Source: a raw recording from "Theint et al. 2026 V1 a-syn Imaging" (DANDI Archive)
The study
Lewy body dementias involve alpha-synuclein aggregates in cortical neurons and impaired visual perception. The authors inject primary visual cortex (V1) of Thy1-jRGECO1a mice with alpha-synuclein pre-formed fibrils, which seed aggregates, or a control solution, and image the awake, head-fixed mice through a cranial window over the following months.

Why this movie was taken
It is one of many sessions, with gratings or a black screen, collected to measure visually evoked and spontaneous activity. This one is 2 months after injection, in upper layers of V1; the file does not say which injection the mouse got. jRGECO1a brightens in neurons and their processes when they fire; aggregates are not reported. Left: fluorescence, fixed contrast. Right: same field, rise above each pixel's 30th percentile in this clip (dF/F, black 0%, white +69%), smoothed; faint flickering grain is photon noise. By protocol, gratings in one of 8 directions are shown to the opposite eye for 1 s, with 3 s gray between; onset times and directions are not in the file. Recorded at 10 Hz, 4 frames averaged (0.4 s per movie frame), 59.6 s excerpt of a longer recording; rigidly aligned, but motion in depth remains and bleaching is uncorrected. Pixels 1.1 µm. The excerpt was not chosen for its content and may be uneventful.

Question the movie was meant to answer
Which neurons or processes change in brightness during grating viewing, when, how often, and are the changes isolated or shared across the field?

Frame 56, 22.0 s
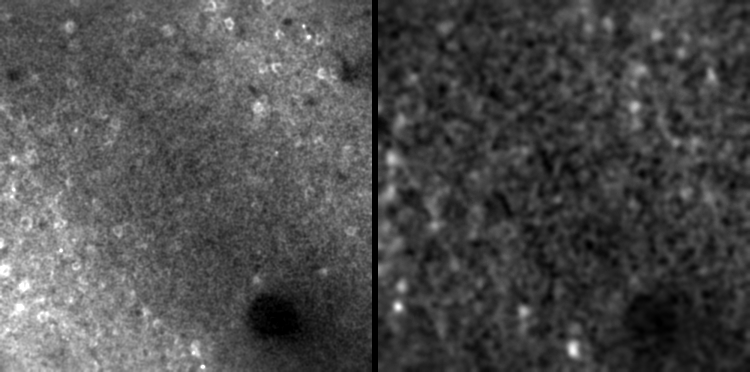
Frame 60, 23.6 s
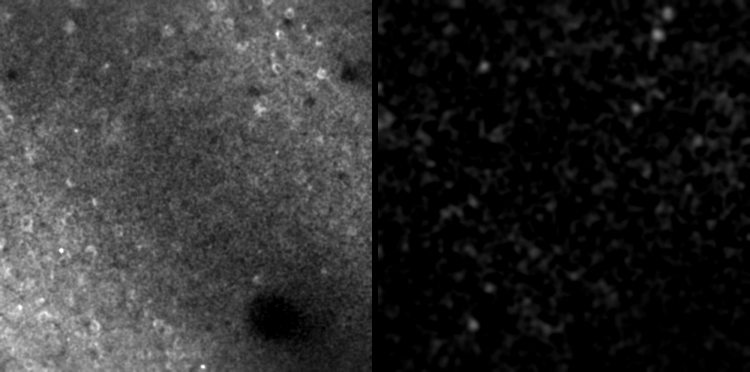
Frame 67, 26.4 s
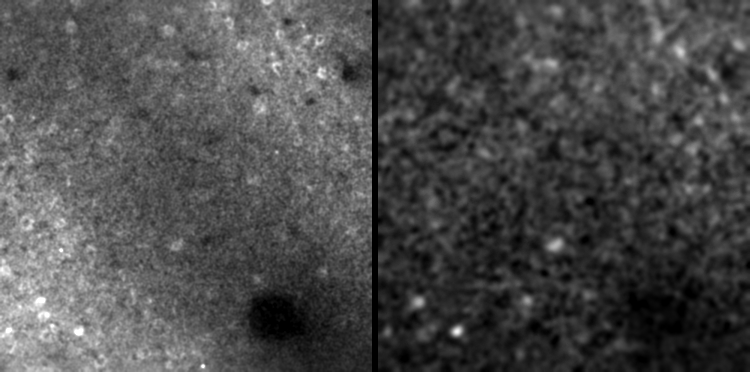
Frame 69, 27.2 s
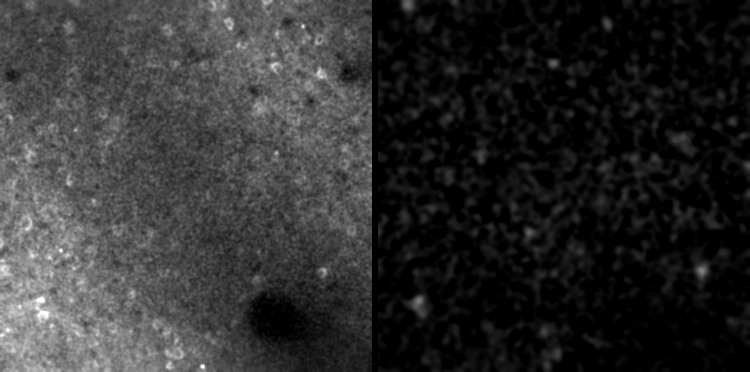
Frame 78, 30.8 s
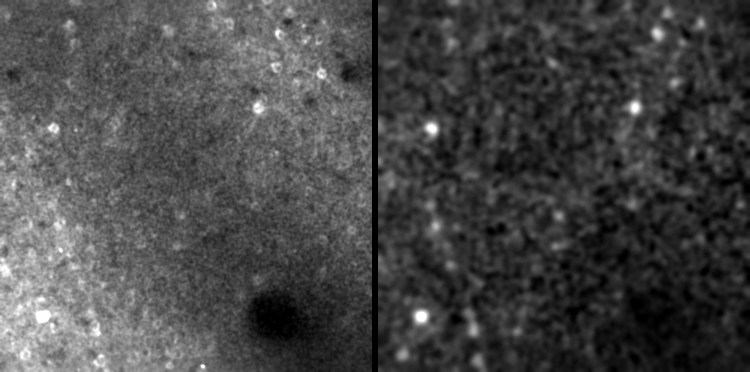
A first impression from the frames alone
A pair of neighbouring spots brightens together repeatedly and may be joined to a curved process. Seen in the close-ups: two spots with constant separation and similar brightness light together at 30.4 and 54.4 s, and faintly at 57.6 s. At 22.0 s weak spots sit at the same places, and a thin curved line runs to one of them from the side of the soma beside the small dark gap. The notes do not describe this pair. The 22.0 and 54.4 s events are about eight grating cycles apart. Inference: the spots may be two neighbouring somata sharing input, or two parts of one neuron such as branches crossing the plane. Equal amplitude at each event would favour one cell or very strong shared drive.

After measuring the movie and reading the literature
Two neighbouring spots often brighten together, not always
Two cell-body-sized spots about 22 micrometres apart in a mouse's visual cortex often light up together, but one also lights up without the other in at least two firmly checked moments, so they are more likely two neurons with partly shared activity than two parts of one cell.

The tests that would settle this cannot be run here: the movie holds 0.4 s averages, so the spots cannot be correlated at 10 Hz, and there is no z-stack or record of grating direction.

What is seen: two cell-body-sized spots, about 22 µm apart in V1, brighten together at all four times the reader gave, weakly at 57.6 s, and also at 6.0 s. The coupling exceeds chance: background-subtracted correlation is 0.35, none of 131 time-shifts reaches it, and random places rarely do. About half the raw correlation (0.66) is the shared brightening of the field.

The pair also comes apart. The right-hand spot peaks eight times, and in five its neighbour is at baseline. Two of these five, at 2.8 and 22.8 s, withstand both a held-out-half check and every background correction; the others are weaker. The split is one-sided: no event of the left-hand spot alone is firm. A branch that sometimes fails to follow its cell body could show this. Yet both spots have the size of cell bodies, the left one brightens fully in joint events and not at all in the two firm ones, and no bridge appears when joint frames are averaged. Two neurons remain the better account, at about 80%.

The curved line appears in one frame of 150 and in none of ten other active frames of the spot it touches. Its path was chosen after seeing it. It does not show that the two are joined.

The cause of the shared activity is untested. The field pulses every 3.98 s, matching the gratings, but joint and solo events both fall mostly near that peak, and the trial-by-trial correlation is not significant (15 trials, p 0.12). Some correlation outlasts removal of the mean cycle (0.24), which direction preference or arousal could supply.

Processing could contribute. Averaging four frames would merge events less than 0.4 s apart, smoothing of 1 px cannot bridge 20 px, depth motion remains, and a 60 s excerpt gives few events. The measurements used the fluorescence panel, not the heavily smoothed one.

The pair is not unusual: 7 of 241 neighbouring pairs are more correlated, and strong pairs are about as common far apart as close together in five of six movies. It was not found at the matching place one month later. Weak local similarity in mouse V1 is established (PMC4974656). The source paper was unreadable and the treatment is unknown, so nothing bears on alpha-synuclein. The finding is ordinary.

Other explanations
1. Two parts of one neuron (about 15%). For: one-sided dissociation, equal joint amplitudes; a soma-dendrite pair elsewhere in this movie gave only r 0.41, and its dendrite rose only to z 1.5 and 2.6 in the two soma events, so low r and missing events do not by themselves exclude one cell. Against: both spots are soma-sized, A reaches full amplitude in joint events but none at 2 firm B events, and no bridge appears in averaged joint frames.
2. Shared neuropil or motion as the full explanation (about 5%). It explains about half the raw correlation (0.66 falls to 0.31-0.36), but joint frames survive subtraction. Residual depth motion was not measured.
3. The line is A's own process (about 10%): 0 of 10 repeats. A passing dendrite during a field-wide rise, or grain, fits as well.
4. Special coupling, sister cells or an effect of fibrils (about 3%): untested; treatment unknown.
5. Same direction eight cycles apart: cannot tell. Population similarity at lag 8 is 0.07 over 7 comparisons, the highest lag but small and without a null.

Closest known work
Nearest: PMC4974656 (passages opened), weak local clustering of tuning in layer 2/3 pyramidal cells of alert mouse V1, length constant about 38 µm. Same: neighbours with partly similar responses. Differs: many pairs and known stimuli, against one pair with unknown onsets. Nothing general is left as new; only this unreported single pair.
PMC5078743 (passages opened): similarity of orientation preference limited to about 5 µm horizontally, so a 22 µm pair would not be expected to be specially alike.
PMC8643497 (passages opened): pairwise correlations in S1 after striatal fibril seeding, raised during whisking, unchanged when stationary. Differs: area, seeding route, behaviour; treatment unknown here.
PMC6974354 (abstract only): coupling of soma, trunk and tuft in layer 5, relevant to the one-cell rival.
PMC8284639 (abstract only): model of gap-junction-coupled excitatory cells; not tested here.

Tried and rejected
Without the three strongest joint frames r falls to 0.25. Trial correlation: not significant. Claim of five independent B events: narrowed to 2 firm of 5. Claim that A also fires alone: dropped. Pair as exceptional: rejected; 2.6% of all pairs of detected spots and 7 of 241 neighbouring pairs exceed it, and B matches distant cells better (to 0.48). Frequency of r >= 0.37, near vs far: similar in 5 of 6 movies (2.8 vs 2.7%, 2.8 vs 2.6, 0.8 vs 0.8, 0 vs 0.1, 1.8 vs 1.8) but 2.2 vs 1.2% in rec_16236240, only 4 pairs. A first line test sampled about 3 px off the ridge and was redone. A 10 Hz correlation cannot be run on 4-frame averages.

